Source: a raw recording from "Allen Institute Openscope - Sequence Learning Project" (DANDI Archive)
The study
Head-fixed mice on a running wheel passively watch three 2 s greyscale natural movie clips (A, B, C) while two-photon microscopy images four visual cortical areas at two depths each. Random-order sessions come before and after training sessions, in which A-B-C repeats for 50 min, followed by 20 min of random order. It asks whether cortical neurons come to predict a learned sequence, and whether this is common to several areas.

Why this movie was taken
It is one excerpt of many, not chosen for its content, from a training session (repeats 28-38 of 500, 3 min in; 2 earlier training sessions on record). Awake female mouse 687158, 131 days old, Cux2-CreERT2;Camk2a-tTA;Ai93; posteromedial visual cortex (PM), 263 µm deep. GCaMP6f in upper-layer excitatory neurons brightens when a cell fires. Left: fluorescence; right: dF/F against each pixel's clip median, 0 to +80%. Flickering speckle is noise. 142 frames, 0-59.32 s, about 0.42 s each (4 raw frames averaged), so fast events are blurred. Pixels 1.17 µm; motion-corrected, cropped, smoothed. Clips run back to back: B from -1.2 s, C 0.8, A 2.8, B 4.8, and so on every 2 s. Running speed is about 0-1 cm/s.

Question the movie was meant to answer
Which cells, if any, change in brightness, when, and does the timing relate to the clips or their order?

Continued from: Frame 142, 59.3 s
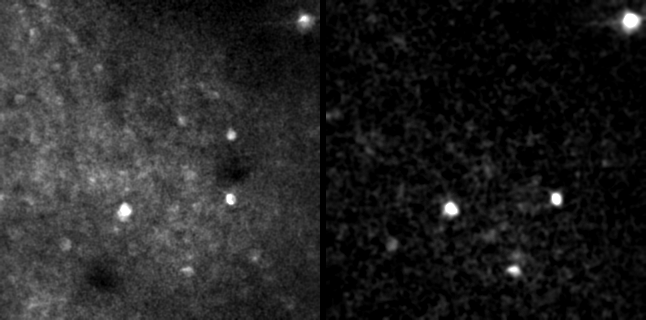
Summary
PM's upper-layer neurons combine visual input with recurrent, feedback and arousal signals. Spiking admits calcium, GCaMP6f brightens, and the signal fades as calcium is cleared. Here a few neurons burst at a time while most stay near baseline.

Early on, a soma left of the dark gap bursts in A (2.9 s, again at 4.6 s). The high-baseline neuron then fills its dendrites with calcium (4.2-5.5 s). A further-left soma bursts in the first two A passes (3.8, 9.7 s); by 12.6 s the patch is nearly quiet. An upper-left soma fires in the third A (16.4 s), and a soma above the cluster fires late in four successive B passes (18.5-36.6 s). A scattered group fires together in mid-B (29.9 s), then activity concentrates in a tight cluster (30.7-32.4 s). A second, brief co-active event spans a C-A switch (38.7 s). Later, small sets take turns: an intense upper-right source (50.5 s), early-A somata (51.3 s), a lower-left group (56.4 s) and a final set in B (58.9-59.3 s) that includes three cells of the 29.9 s group. Shared input or recurrent excitation probably recruits these groups; the movie does not show which.

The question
Partly answered. Individual cells clearly change, including the gap-left soma (2.9, 4.6, 25.2, 51.3 s; a neighbour fires at 44.6 s), the cluster, the right-margin cell and the upper-right source (50.5, 59.3 s). Most timing relates only loosely to the clips, with two exceptions. The soma above the cluster peaks 1.6-1.9 s into B at 6.7 (weakly), 18.5, 24.4, 30.7 and 36.6 s, then lapses. The upper-left soma peaks 1.2-1.6 s into A at 10.1, 16.4, 46.3 and 58.1 s and hardly rises elsewhere. Among 18 repeatedly active cells the first is phase-clustered just beyond chance and the second only suggestively so; no cell in a random-order recording from the same mouse shows such clustering at the same 6 s period. These fit unreliable visual responses. The right-margin cell favours A and C-A switches, but also fires in B and C. The 29.9 s group is absent at similar B phases. No cell follows a clip on every pass. Order effects are not answered: fixed order confounds anticipation with image drive, and random-order sessions are needed.

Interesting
1. Neighbouring somata in the cluster burst in overlapping but staggered fashion (30.7-32.4 s), and three scattered cells of the 29.9 s group fire together again at 59.3 s. They may be recurrently connected or share input. The timing is fairly certain, the connection speculative. Full-session correlations against distance, with faster imaging and targeted photostimulation, would test this.

2. The high-baseline neuron stays bright but fills its dendrites only during its early bursts (4.2-5.5 s). Its soma then dims with a time constant near 3 s, several times slower than the 0.5-0.8 s of typical bursts here, and from about 18 s its fluorescence stays flat, so bleaching or progressive quieting is not the explanation. High expression that buffers calcium, or prolonged firing, could slow the decay. I am confident of the dendritic event, unsure of the cause. Longer recordings and post hoc expression measurements would help.

3. The upper-right source flares in a dark region, dims over about 3 s, then returns in place (50.5, 59.3 s). It is probably a neuron firing intense bursts, moderately sure. Abnormal excitability is possible: epileptiform events were reported in one of seven mice of this genotype [PMC5604087], but those are broad population events, and this flare is confined to one cell. A z-stack, targeted electrophysiology and histology could decide.

